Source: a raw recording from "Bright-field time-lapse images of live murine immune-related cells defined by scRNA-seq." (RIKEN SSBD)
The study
Single live mouse cells were filmed in bright field, then isolated by an automated cell picker and profiled by single-cell RNA sequencing, which gave each cell its type. One set covers three cell lines (T cell, leukemia, hematopoietic progenitor), apparently imaged as a mixture (inferred from the file name); the other covers primary blood CD4+ T, CD8+ T and B cells.

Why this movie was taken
It is one of many single-cell recordings in a collection pairing label-free movies with sequencing-based cell types, and was not chosen for any event. This cell was assigned to the hematopoietic progenitor line. Nikon Ti2-E, 20x objective, one focal plane, no fluorescent marker; grey levels are optical contrast and depend on focus. 30 frames, 1 min apart, 0 to 29 min. The field is a 32 x 32 µm crop, enlarged 4x (0.08 µm per pixel as shown; original 0.32), with fixed contrast and no averaging. The crop appears re-centred on the cell in each frame, so travel cannot be measured. No treatment is recorded; medium, temperature and substrate are unknown.

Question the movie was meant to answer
What do the outline, size and internal texture of this cell look like over 29 min, and do they change?

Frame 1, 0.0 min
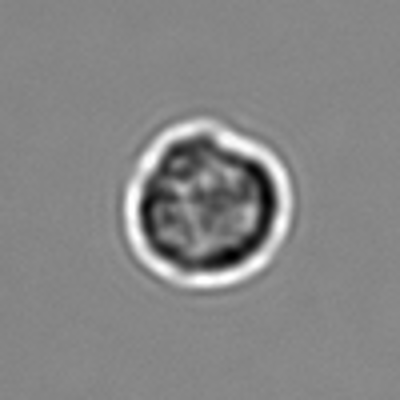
This hematopoietic progenitor-line cell is resting as a single rounded body, intact and probably alive, with its surface slightly deformed on one side. Cells of this kind generally grow in suspension. Cortical tension from actomyosin beneath the plasma membrane pulls them toward a sphere, and local actin assembly or brief detachment of membrane from cortex pushes out ruffles or blebs. A large nucleus usually fills most of the cell, leaving a thin layer of cytoplasm with mitochondria and vesicles.

Here the cell body is about 11 µm across inside its refractive rim, and the unbroken, strongly contrasting edge fits an intact membrane around dense contents. The outline is smooth except for a low, blunt peak flanked by shallow indentations, where the cortex is probably protruding or relaxing locally; one frame cannot separate a ruffle, a bleb or a fixed irregularity. Just beneath it lies a small ring-like structure with a lighter centre, possibly a vesicle or clustered organelles. The rest of the interior is mottled, with no resolvable nuclear border, chromosome plate or cleavage furrow, so nothing indicates division.

With no treatment recorded, the movie tests how stable this shape and texture are over 29 minutes, and whether the uneven side is an active region of cortex.

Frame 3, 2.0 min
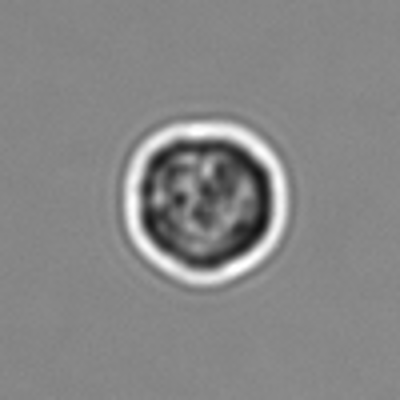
The progenitor cell is remodelling its surface within a minute or so, which makes the uneven side a shape change in progress or a feature turning out of view, rather than a permanent bump in profile. The low peak first broadens into a rounded lobe between deeper indentations, while shallower notches give the rest of the outline several lobes. By 2 min the lobe is gone and the cell is nearly round, with only a blunt corner on the opposite side.

Blebs in other cells typically swell in seconds and are drawn back over a minute or two as actin and myosin rebuild the cortex beneath them, so a cycle of this kind is probable. Actin-driven ruffling or rolling of a loosely attached cell could look similar.

The ring-like structure can no longer be identified and the mottling has rearranged, through organelle movement, rotation or a focus shift. The cell's diameter is little changed, so there is no sign of marked swelling or shrinkage.

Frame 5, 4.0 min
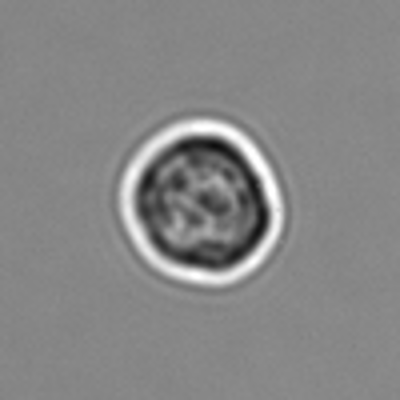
The progenitor cell keeps redistributing its surface deformations, so the cortex is active around much of its circumference and not only on the side that was first uneven. By 3 min the body is slightly oval, with shallow dents on opposite flanks. By 4 min one flank has flattened between a rounded end and a blunt shoulder, and another shallow dent sits beside a second corner. Locally uneven actomyosin tension, with cytoplasm shifting toward softer regions, would probably produce this on a scale of a minute.

From 2 to 3 min, a pale spot and neighbouring dark patches stay in roughly the same places while the outline changes, which weakens the rolling explanation for that step. The texture rearranges more by 4 min, when rotation or refocusing could contribute. A dark central patch could be a nucleolus or clustered organelles, and a thin arc inside the dented edge might be a membrane fold or a cortical remnant beneath a small bleb.

Overall size hardly changes, so the cell appears to be reshaping a nearly constant volume.

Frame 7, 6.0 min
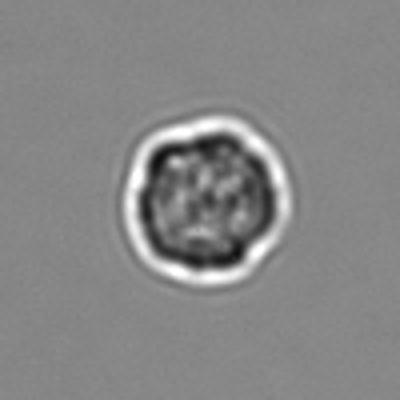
The progenitor cell's cortex is now deforming at several places at once, giving a more lobed outline than the smoother shape at 4 min. At 5 min the body is angular, with a distinct notch beside one rounded end. By 6 min that notch has largely smoothed out, while a deeper one has opened on the other side of the same end and shallower dents separate broad lobes on the opposite half. Rotation could carry one notch around, but would not by itself explain the extra dents. Small patches of cortex are therefore probably tightening while neighbouring patches relax or protrude; low, broad blebs and actin ruffles both remain possible.

The dark central patch becomes irregular and then breaks into smaller spots, which weakens its reading as a nucleolus and favours shifting organelles or a change in the optical section. An arc again lies inside the end between the dents, perhaps a membrane fold.

The cell keeps about the same size and sheds no visible fragments, so this lobing does not suggest apoptotic breakup.

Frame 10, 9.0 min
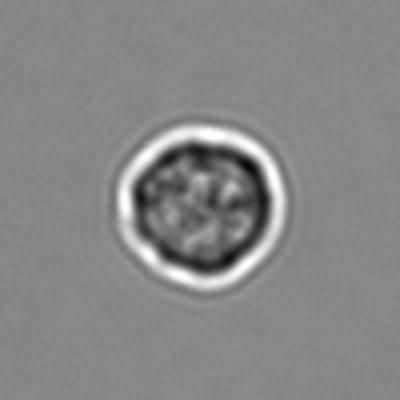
The progenitor cell makes and loses small protrusions within a minute or two, then settles into a smoother outline, so its cortex is still active but is not building a lasting front or tail. By 7 min the deep notch has opened out and one flank carries a blunt corner beside a dent. At 8 min that corner is lower, and the opposite flank bears a narrow bump about 2 µm wide, with a dark spot at its tip and a break in the dark rim at its base. By 9 min the bump is gone, leaving a blunt shoulder nearby.

This brief, local bulge fits a small bleb, with cytoplasm pushing through a weak patch of cortex before actomyosin pulls it back. The dark rim is optical, however, so its break does not prove a cortical gap; a ruffle is possible.

Dark patches near the centre and one flank stay in roughly similar places from 7 to 9 min, which argues against wholesale rolling. Overall size again holds nearly steady.

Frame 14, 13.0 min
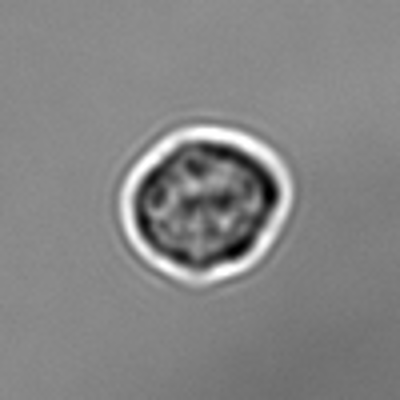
The progenitor cell is still redistributing tension around its cortex, passing through an oval and then an angular shape instead of settling into the smoother outline of 9 min. By 10 min it has lengthened across one axis, with a sharp notch and a dark line running inward, probably a membrane fold. The notch becomes shallow by 11 min, and by 12 min the outline has several straight facets meeting at blunt corners, as if stretches of tense cortex lay between softer points. At 13 min one corner bulges more, and a small pointed bump appears elsewhere, flanked by dents and with a pale gap in the dark rim. This resembles the bump at 8 min, so a small bleb is possible, but one frame cannot show whether it will retract.

Dark patches stay in the same half of the cell from 10 to 12 min while the outline changes, which favours reshaping over rolling. They look more discrete from 12 min, through organelle clustering or a focus change; uneven background shading at 13 min makes the darker rim unreliable evidence of densification. Overall size is little changed.

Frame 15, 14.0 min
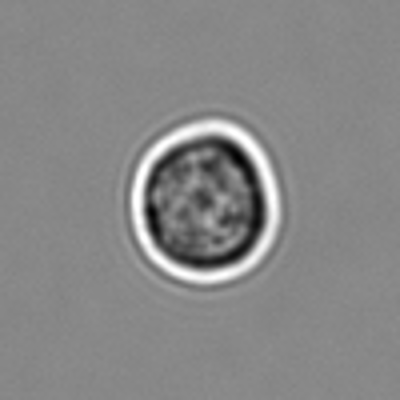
The progenitor cell has pulled in its surface irregularities and rounded up within a minute, so the small pointed bump at 13 min was temporary, unless the cell turned it out of view. The bump, its flanking dents and the bulging corner are gone; a nearly smooth, slightly egg-shaped outline remains, with one blunt, narrower end. Recovery this fast fits bleb retraction, with actomyosin probably rebuilding under the bulge and evening out cortical tension, although a collapsing ruffle would look similar.

The cell's long axis now lies roughly across its former one, and its outlined area is about 7% smaller. A cell that rounds up can become taller and cover less area at constant volume, so this is not evidence of shrinkage; the edge is also sharper, so tilting or a focus change could contribute.

The large dark patches have given way to finer mottling around one central spot. With the outline changed too, this step fits rotation or refocusing as well as organelle movement. The edge remains continuous, with no cleavage furrow or shed fragments.

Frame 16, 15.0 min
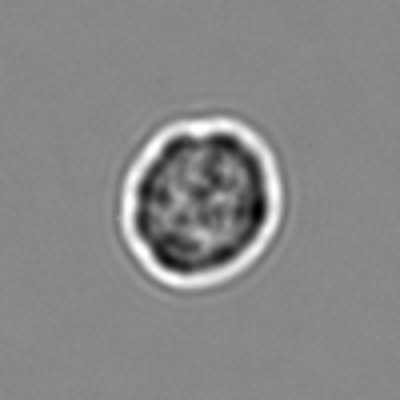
The progenitor cell has lost its smooth, rounded shape within a minute, so the rounding at 14 min was a brief pause in cortical activity and not a lasting relaxation. A sharp notch, under 1 µm deep, now indents the cortex beside the former blunt end, and shallower dents scallop one flank as far as the opposite end. Several cortical patches are probably contracting while the stretches between them relax or bulge, since simple rotation of the smooth cell would not readily produce so many dents.

At the end opposite the notch, a dark curved band about 3 µm long lies inside a rounded lobe, separated from the rim by paler material. Like the earlier arcs, it could be a membrane fold, old cortex beneath a low bleb, or aligned organelles. A central dark spot stays near its place while the surrounding texture coarsens.

The cell's outlined area has largely recovered, which supports the view that the decrease at 14 min was not lasting volume loss.

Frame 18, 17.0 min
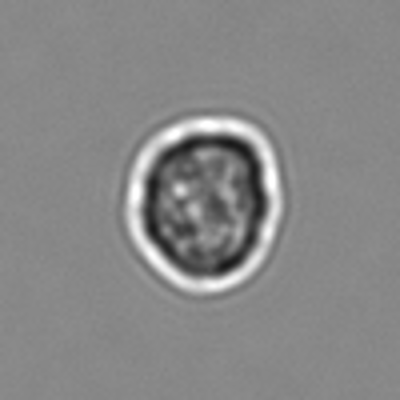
The progenitor cell has evened out its sharpest indentation and then lengthened, so the contraction seen at 15 min was local and short-lived. By 16 min the notch is gone and the outline is faceted, with blunt corners between shallow dents. By 17 min most of these have smoothed into an egg shape about 15% longer than wide, leaving one low corner between two dents on a flank. Actomyosin tension is probably relaxing in some patches and rising in others, pushing cytoplasm toward the narrower end, although tilting could contribute.

The curved band inside the lobe fades by 16 min and is gone by 17 min, which suits a temporary fold or cortical remnant better than a fixed structure, but refocusing could also hide it. A pale spot in one half at 16 min may be the more compact one about 1.5 µm away at 17 min, perhaps a vesicle or lipid droplet. A turn of the whole cell by about 25° would carry it most of that way and also fits the surrounding mottling better than no turn, so the spot need not have moved through the cytoplasm. The dark rim becomes more even, possibly through focus. Overall size hardly changes, and no lasting front or furrow forms.

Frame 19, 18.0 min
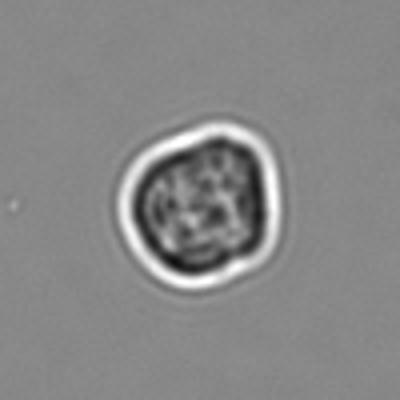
The progenitor cell has traded its smooth egg shape for a lobed one within a minute, so cortical contraction has simply moved to new sites. One flank beside the former broad end has flattened inward by roughly 1 µm, leaving a blunt peak, while the adjoining side bulges slightly. A notch has opened near the opposite end, and the low corner seen at 17 min has smoothed away. Cytoplasm displaced from the tightened flank probably fills the neighbouring softer region.

A dark central patch, a second dark spot and a pale spot between them stay in similar places, so local reshaping explains this step better than rolling. The compact bright spot has faded, perhaps by leaving the focal plane.

A dark arc about 3 µm long again lies inside a rounded lobe, beside the new notch. It could be a temporary fold or cortical remnant, but an equally distinct arc lies at the same depth, about 2 µm, beneath the bulging side away from the notch, so aligned organelles or an optical fringe of the edge remain just as possible. The cell is shorter and wider, with little change in outlined area.

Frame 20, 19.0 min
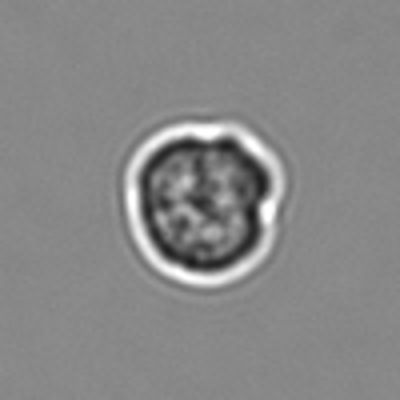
The progenitor cell has tightened its cortex at two sites bordering one broad end, leaving a lobe about 7 µm wide between them, while the rest of its surface has rounded out. The flank that flattened by 18 min now bulges again apart from a narrow dent near the former peak, and the notch near the opposite end has smoothed away. A sharper notch, about 0.7 µm deep, cuts into the previously smooth side, and a shallow facet lies on the lobe between the two dents.

Turning the cell could carry the old notch to the new site, but would not also restore the flattened flank, and the interior pattern shifts by only about 10°, far less than the notch would need. Patches of actomyosin are therefore probably contracting and relaxing independently. The lobe is broad for a single bleb.

The dark arc has largely faded as its neighbouring notch smoothed, which fits a temporary fold, though refocusing could hide it. One dark spot stays near its place while the central patch becomes a branched streak, perhaps through organelle movement. Outlined area is at most slightly smaller, and the lobe remains broadly continuous with the body, unlike a dividing cell.

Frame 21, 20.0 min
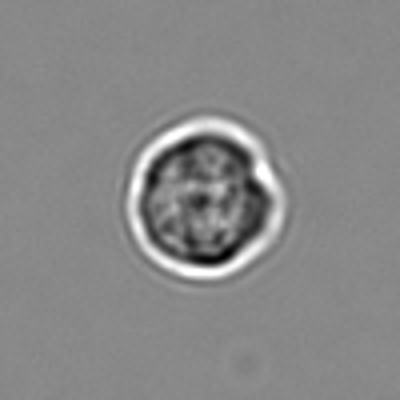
The progenitor cell has swapped the two-dent shape for a single notch and a new corner, so its cortex is still being remodelled while the body may also have turned slightly. The dent on the broad end has nearly flattened out, and the lobe's shallow facet has smoothed. The notch beside the new corner lies about 3 µm along the edge from the notch at 19 min.

A turn of roughly a third of a right angle could carry the old notch there and bring the other dent to a faint facet. Some dark interior spots shift in the same sense, so rotation is more plausible here than in most earlier steps. It does not account for the blunt corner or the straight facet on its far side, both formed where the edge was rounded. Cytoplasm is probably pushing into a soft patch between tighter stretches of cortex.

The greyer, diffuse material beneath the corner might be a low bleb, or simply membrane out of focus. Outlined area has dropped by about 7% in the minute, as it did at 14 min; a taller, rounder cell or a tilt would give this without any loss of volume.

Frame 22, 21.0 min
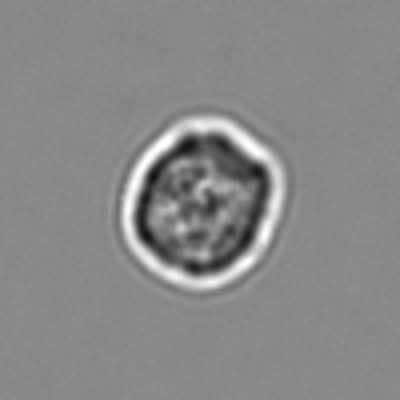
The progenitor cell has pulled out its deep notch within a minute and lengthened slightly, so that contraction was as brief as the earlier ones. A straight, faintly hollow flank about 4 µm long now joins a shallow dip at one end, with a pale gap in the dark rim, to a blunt corner.

Beneath this flank lies an even grey zone lacking the mottling elsewhere. Cytoplasm with few organelles, as in a newly filled or flattening bleb, would look like this, though out-of-focus membrane remains possible.

A turn of about 60° could carry the old notch to the shallow dip and the grey material under the previous corner to this zone, in step with each other. The mottled interior does not settle it: it fits no single turn clearly, and its best match is a smaller turn of about 35°. Rotation alone would not flatten the bulging lobe, so the cortex must also have reshaped. The outlined area is about a tenth larger, which undoes the dip at 20 min and returns the cell to its usual size.

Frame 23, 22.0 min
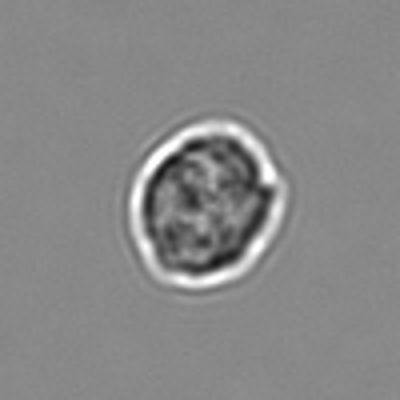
The progenitor cell has cinched its cortex sharply at one point, turning the hollow flank of 21 min into a rounded lobe that ends in a steep notch about 0.7 µm deep. The blunt corner beyond it has become a short pointed shoulder. A turn of about 15° could move the corner to this position, but could not deepen the notch or round the flank, so local actomyosin contraction is the likelier cause, perhaps beside a small ruffle or bleb.

The even grey zone beneath that flank is now mottled, as expected if organelles re-entered a flattening bleb, though refocusing could also do this. Inside the lobe, a faint dark arc again lies beside a fresh notch, as at 15 and 18 min. A membrane fold or cortical remnant is possible, but similar dark bands have lain at much the same depth, about 2 µm, beneath smooth edges, so the pairing may be coincidence or an optical fringe.

The pale-gapped dip has smoothed away, and a new blunt corner has formed on the side opposite it. The outlined area is about 6% smaller, within the earlier range, and one sharp notch with no partner opposite does not resemble a cleavage furrow.

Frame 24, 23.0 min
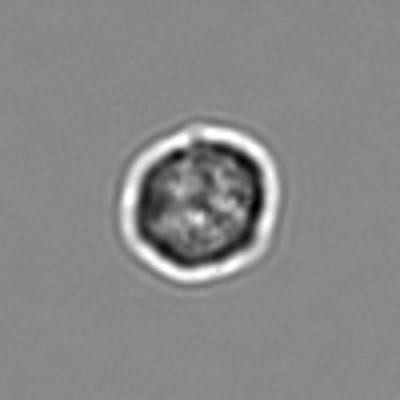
The progenitor cell has released its sharp notch within a minute and drawn into a compact, nearly equal-sided shape, so this contraction was as short-lived as the others. The rounded lobe and pointed shoulder are gone. Several straight facets now meet at blunt corners, much as at 12 min, which suggests that tension is spread more evenly around the cortex without fully relaxing.

One corner forms a low peak with a gap about 1 µm wide in the dark rim, resembling the bumps at 8 and 13 min. A small bleb or ruffle is possible there. A turn of about 80° could instead have brought the old shoulder to this site, but the notch beside it would still have had to smooth out.

The faint arc has disappeared with its notch, as a temporary fold would, though a focus change could also remove it. The interior is rearranged around a compact bright spot, perhaps a vesicle or lipid droplet, though rotation or refocusing could contribute. The body inside the rim covers about 4% less area than a minute ago and a tenth less than at 21 min, as little as at 14 min, through rounding up, a focus change or a real loss of volume.

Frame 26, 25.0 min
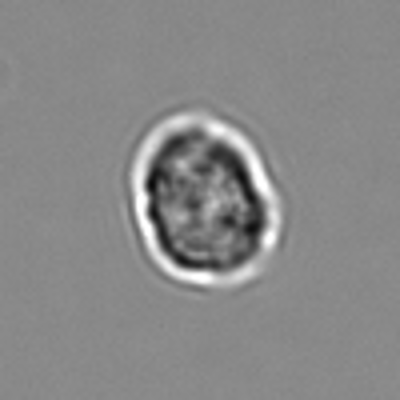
The progenitor cell first evens out its surface, then breaks out of that compact shape and lengthens, so the cortex again tightens only briefly before yielding. By 24 min the low peak and its rim gap are gone, as expected if a small bleb or ruffle was drawn back, leaving a rounded body with a few blunt facets. By 25 min the cell is about 1.3 times longer than wide, its most elongated shape so far. Its flanks have drawn inward, probably because actomyosin tension around the middle pushes cytoplasm toward softer ends; tilting could contribute. One end is rounded, while the other carries a dent about 0.4 µm deep beside a stretch where the dark rim thins and breaks, as over a low bleb or an edge out of focus.

Shallow dents lie on roughly opposite flanks, but neither cuts deeply and no chromosome plate is resolved, so a cleavage furrow is not supported. Beside one dent a lobe bulges, with dark spots near its edge, perhaps displaced organelles.

The compact bright spot is no longer identifiable and the mottling rearranges, while the paler, less even rim suggests altered edge height or focus. The outlined area is the smallest so far at 24 min and only slightly larger at 25 min, so for three minutes the cell has covered about a tenth less area than in its first 19 minutes. Unlike the dips at 14 and 20 min, this one has not reversed within a minute; a taller cell, a focus change or some loss of volume could each explain it.

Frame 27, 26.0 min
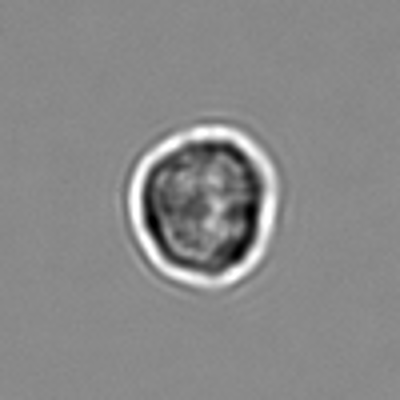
The progenitor cell has relaxed the tension that narrowed its middle and rounded up again within a minute, so the elongation at 25 min was one more transient shape and not the start of polarization. Both flank dents and the bulging lobe are gone, and the body is now only about 1.1 times longer than wide, with blunt corners between short facets. Because the opposed dents were released instead of deepening, a cleavage furrow is now still less likely. Tension has probably evened out around the cortex, letting cytoplasm flow back from the ends, although tilting could contribute.

The central dark patch lies near its former place, and two dark spots near one flank may be the same pair shifted by about 1 µm. The rest of the interior matches poorly, turned or unturned, so reshaping, a moderate turn and refocusing cannot be separated here. A darker crescent nearby, under the edge, could be gathered organelles or thickened cytoplasm, but the stronger, more even rim suggests that focus or edge height also changed. Outlined area stays about a tenth below its level in the first 19 minutes.

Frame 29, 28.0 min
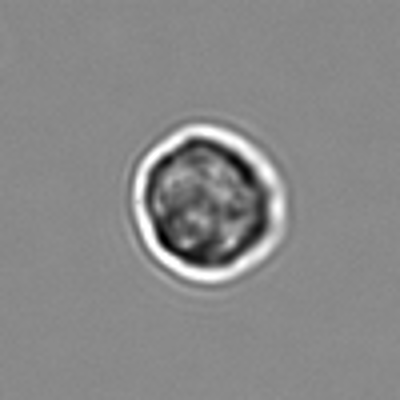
The progenitor cell smooths its cortex for about a minute and then deforms it again, so the rounding at 26 min did not mark a return to rest. By 27 min most facets have merged into an egg shape about 1.2 times longer than wide, with one blunter, narrower end. By 28 min that end has broadened; a low corner with a shallow dent beside it has formed at the opposite end, and one flank bulges between two slight indentations. Turning the smooth egg would not create these dents, so patchy actomyosin contraction is probably pushing cytoplasm into a softer stretch of cortex. The rim is paler and more diffuse along the bulge, as over a low bleb or ruffle, though a tilted edge would look similar.

The dark crescent at 26 min blends into a more even band, so it was probably not a fixed structure. The interior mottling rearranges too much to tell organelle movement from rotation or refocusing. At both times the outlined area is the smallest of the movie so far, about an eighth below its level in the first 19 minutes. The edge is especially sharp at 27 min, so focus or a taller shape may account for part of this, but a modest loss of volume is possible. No furrow or fragments appear.

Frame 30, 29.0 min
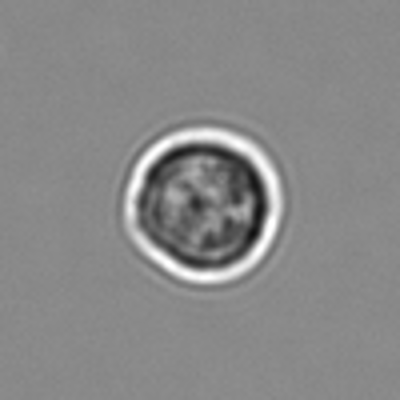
The progenitor cell ends the movie by evening out its cortex again: the low corner, dent and bulge of 28 min are gone within a minute, leaving a nearly round body. One flank remains straight or faintly hollow for about 4 µm and ends in a blunt, rounded lobe. Inside that lobe a dark arc runs about 1.6 µm beneath the edge, where the rim is paler, as if membrane had lifted from an older cortex in a low bleb. A membrane fold, aligned organelles, an optical fringe or an edge tilted out of focus could look similar. A turn of the cell by about 35–40° fits both the interior pattern and the outline, so the cell probably rotated as well as smoothing its cortex.

Outlined area rises by about 4% but ends roughly a tenth below its starting value. Over 29 minutes, the cell kept an unbroken edge while repeatedly deforming and rounding up, usually within one or two minutes. From 23 min onward it covered about a tenth less area than in its first 19 minutes, which could mean a taller shape, a focus change or a modest loss of volume. It formed no lasting front, division furrow or shed fragments. This fits a living, unpolarized cell with restless actomyosin tension, although brightfield cannot show actin or myosin directly, and one-minute sampling may miss whole bleb cycles.

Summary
A progenitor-line cell held round by a tense actomyosin cortex probably changes shape when tension becomes uneven: tight patches dent inward and cytoplasm pushes softer ones outward. This cell, about 11 µm across, reshaped repeatedly. The low peak at 0 min was gone by 2 min, and by 6 min several dents divided the outline into lobes. Small bumps appeared at 8 and 13 min and were gone a minute later. The cell rounded up at 14 min, was notched again by 15 min, and passed through lobed (18–19 min), sharply notched (22 min) and faceted (23 min) shapes. It lengthened to about 1.3 times its width at 25 min, relaxed by 26 min and ended nearly round at 29 min. Its outlined area held near 90 µm² for most of the first 22 minutes, then stayed about a tenth lower from 23 min to the end. No lasting front, division furrow or shed fragments formed. Some turning probably added to the changes, most clearly by about 35–40° at 28–29 min and about 25° at 16–17 min, but cannot explain dents arising on smooth edges.

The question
The movie answers the question partly. For outline the answer is clear: it changes within one or two minutes throughout, as 0, 13, 18, 23 and 29 min show, and 13–15 min shows a bump lost, rounding and new dents. For size, outlined area dips by about 7% at 14 and 20 min and recovers within a minute each time, but the fall at 22–24 min does not reverse: the last seven minutes average about 81 µm², against about 90 µm² in the first 19 minutes. The smaller outlines tend to have sharper edges, so focus or a taller shape may explain part of this. A T cell on the same plate also came to look slightly smaller, while three progenitor-line cells on other plates did not, so a cause shared across the plate is possible. Volume is not measured, because cell height is unknown. The mottled texture also changes. For much of the first 19 minutes (for example 2–3, 7–13 and 17–19 min) the pattern stays roughly in place while the outline reshapes, which argues against rolling there; from 19 to 28 min it changes too much to separate organelle movement, rotation and refocusing. One cell cannot show what is typical, but those three other progenitor cells and the T cell also change outline between frames, and one of the progenitors pushes out a much larger lobe near the end of its recording.

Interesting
A dark arc lies inside a rounded lobe at 15, 18, 22 and 29 min, beside a fresh dent in the first three cases. It could be old cortex beneath a low bleb, or a membrane fold. My confidence is low, since similar dark bands lie at much the same depth, about 1.6–2.1 µm, beneath smooth edges, so an optical fringe or aligned organelles could look the same. Membrane and F-actin markers, imaged every second or two in three dimensions, would distinguish these.

Small bumps with gaps in the dark rim appear at 8, 13 and 23 min and are gone within a minute. Blebs in other cells grow in 10–30 seconds and retract over one to two minutes [PMC4632591], which suits this timing. I am moderately confident that the bumps are transient, but less sure that they are blebs and not ruffles. Fast imaging with inhibitors of myosin II or Arp2/3 would test this.

The cell rounds up repeatedly without keeping an axis, perhaps because tension builds and yields across an unpolarized cortex, and it ends with a smaller outline. I am fairly confident of both patterns, but not of their cause. Myosin reporters, finer sampling and cell height or volume measurements across the sequenced lines would show whether the shape changes are rhythmic or cell-type-specific, and whether the smaller outline is a real loss of volume, a handling response or focus.

